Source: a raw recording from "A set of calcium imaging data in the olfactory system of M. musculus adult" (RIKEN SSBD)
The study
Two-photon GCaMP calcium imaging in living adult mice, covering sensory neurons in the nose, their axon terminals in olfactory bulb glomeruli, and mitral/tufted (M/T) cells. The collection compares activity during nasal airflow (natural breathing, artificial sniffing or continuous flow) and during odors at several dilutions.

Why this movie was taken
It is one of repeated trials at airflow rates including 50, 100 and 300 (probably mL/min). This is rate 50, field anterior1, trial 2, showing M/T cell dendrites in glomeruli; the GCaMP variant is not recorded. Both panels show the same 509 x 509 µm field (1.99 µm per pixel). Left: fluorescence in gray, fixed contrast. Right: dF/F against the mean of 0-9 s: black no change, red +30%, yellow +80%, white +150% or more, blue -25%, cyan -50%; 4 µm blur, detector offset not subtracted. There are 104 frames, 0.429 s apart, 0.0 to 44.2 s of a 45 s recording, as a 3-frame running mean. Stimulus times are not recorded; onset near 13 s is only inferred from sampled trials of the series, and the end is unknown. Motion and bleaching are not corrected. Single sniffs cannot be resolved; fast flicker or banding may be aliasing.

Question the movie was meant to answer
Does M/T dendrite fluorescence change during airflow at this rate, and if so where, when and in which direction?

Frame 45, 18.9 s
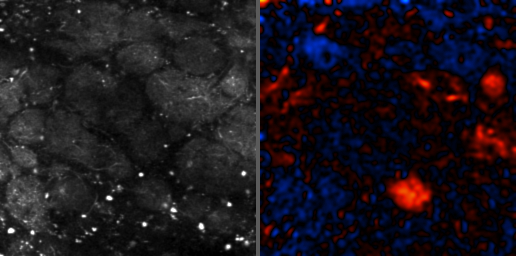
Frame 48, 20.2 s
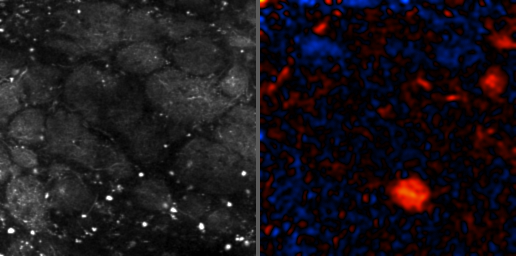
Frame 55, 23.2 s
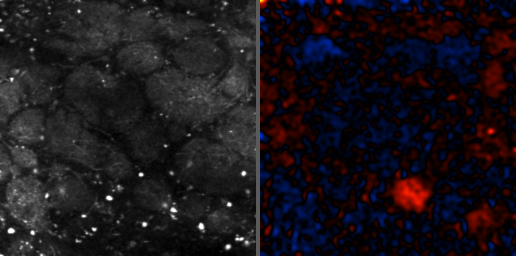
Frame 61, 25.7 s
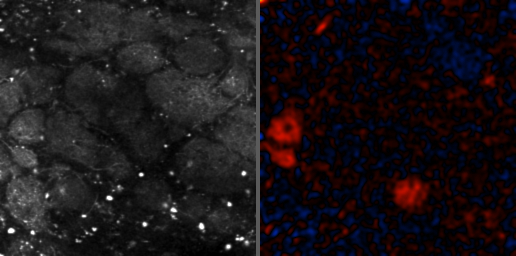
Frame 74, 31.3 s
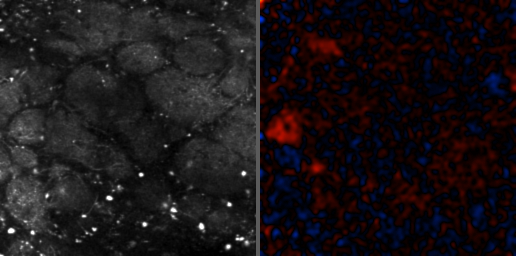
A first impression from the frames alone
Probable off-response in a channel almost ignored at onset. Seen: its tufts stay near baseline while neighbours surge at 13.3-15.9 s, then rise from 23.6 s and peak near +20% about 27.0 s, when the broad response is gone. The notes find this rise in every repeat and place the collapse at higher rates at the same time. Inference: release from inhibition, or a receptor channel driven by falling flow or by the return of breathing-driven air.

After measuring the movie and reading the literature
Glomerulus lights up when nasal airflow seems to stop
In the mouse olfactory bulb, one glomerulus that hardly reacts when air starts flowing through the nose becomes active about eleven seconds later in all six recordings checked, and in the two recordings with faster flow this coincides with the collapse of its neighbours' activity, which suggests, but does not prove, a response to the flow stopping.

What cannot be tested comes first: no movie varies flow duration or lacks flow, and valve, breathing and sensory-terminal records are missing. The trigger and the cause of this event are therefore inferred.

When air starts to flow at about 13 s, most glomeruli in this field of mitral/tufted dendrites brighten strongly. One round glomerulus at the left edge hardly does. Its core gains 10-17%, but in 6 of 6 movies that light grows from the centre outward, as scattered light from neighbours would; a weak real response is not excluded. About eleven seconds later it brightens from inside, with its own borders, reaching +28.6% at 27.0 s and fading over more than ten seconds. The first reader saw this correctly.

The rise is present in 6 of 6 movies (5 independent of the one that prompted it), with late means of 23 to 50% against a baseline-window SD of 1.1%. Drift, focus puncta, saturation and repeated frames do not explain it. The three-frame running mean blurs timing by about 0.4 s but cannot create it.

Is it an OFF response? At rates 100 and 300 the big glomeruli collapse at about 23.6 s, and this one rises most steeply at 23.8 s: 2 of 2 movies where the question can be asked. Against this, the four rate-50 movies show no datable offset, rise about a second later (24.7-25.1 s), and a creep precedes the jump in 4 of 6. Still, the slope steepens after 23.2 s in 6 of 6. A fixed delay after onset remains possible.

The level exceeds the pre-flow baseline in 6 of 6, so it is not simply a return to rest. It is larger after 300, but that is one trial. Other glomeruli do not form a consistent late group: the lower-right one jumps at 100 and 300, two others rebound chiefly at 300, and one recovers from suppression in the four rate-50 trials. Release from inhibition would fit those cases, but this glomerulus shows no clear net suppression during flow, so altered sensory drive at offset is nearly as likely.

OFF responses to odours are established. The nearest paper opened, PMC13066794, shows separate ON and OFF ensembles in M/T dendrites of mouse glomeruli; juxtaglomerular OFF cells follow odour duration (PMC3578271). What is left as new is the stimulus, airflow rather than odour. I found no report of it, but the probable source paper, Iwata et al. 2017, could not be read and may plot it. This is a repeatable new case of a known kind in one glomerulus, with trigger and cause open.

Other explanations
1. Delayed response at a fixed time after onset, about 20%. For: every pulse seems the same length; creep before 23.2 s in 4 of 6; in the 4 rate-50 trials no visible offset. Against: steepest rise coincides with the collapse in 2 of 2 testable movies, and slope steepens after 23.2 s in 6 of 6. Not excluded; it is the first reader's own refutation test and needs varied flow duration.
2. Sensory drive at offset (receptor channel driven by falling flow, odour from stagnant or back-drawn air, renewed breathing airflow), about 35% as the cause. For: M/T suppression is mostly matched by reduced glutamate input (PMC8059884); no net suppression seen here. Against: pre-flow baseline already contains the no-flow or breathing state without such a level, so a transient is needed. Needs terminal imaging and respiration.
3. Valve click, arousal or temperature at offset, about 5-10%. Untested; restriction to few glomeruli argues against a global change.
4. Focus shift, drift, bleaching or haemodynamics, under 3%.
5. Spontaneous activity, under 1%: 6 of 6 at the same time, over 20 baseline-window SDs.
6. Light from neighbours: rejected for the late rise; neighbours are within about 4% of baseline then and the rise peaks inside the glomerulus in 6 of 6. It probably explains most of the onset signal.

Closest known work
Nearest: PMC13066794 (passages opened). Two-photon imaging of M/T dendrites in glomeruli of awake Thy1-GCaMP6f mice: odours activate nearly exclusive ON and OFF ensembles, anticorrelated and long-lasting; authors suggest release from odour-evoked inhibition. Same: compartment, time scale, OFF-active glomerulus with little ON response. Left as new: the stimulus is nasal airflow itself, not odour.
PMC3578271 (passages opened): OFF juxtaglomerular neurons whose latency follows odour duration. It has the duration control missing here. Differs: interneurons, odour.
PMC4219419 (passages opened): mitral cells occasionally show off-responses (citing Davison and Katz 2007; Kato 2012), none in almost 1000 external tufted cell-odour pairs.
PMC3027679 (passages opened): deodorized airflow through the rat nose patterns M/T activity at different rates; the passages read describe no offset response.
PMC8059884 (passages opened): M/T suppression mostly matched by suppressed glutamate input.
PMC8127944 (abstract opening seen only).

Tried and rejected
Breakpoint fits scattered from 21.3 to 23.4 s, so slopes, half-rise and steepest-rise times were used. Dating flow offset from rate-50 movies failed: the broad signal has adapted away by about 18 s. A claim of a general late-active group was dropped: per-movie counts show the other glomeruli switch mainly at 300. The first bleed-through fit was circular (it assumed a silent core); radial profiles replaced it. Gray values have gamma, smoothing and unknown offset, so absolute percentages are approximate. The rate effect rests on one trial each at 100 and 300. Three other listed movies were not opened because of the limit of five.

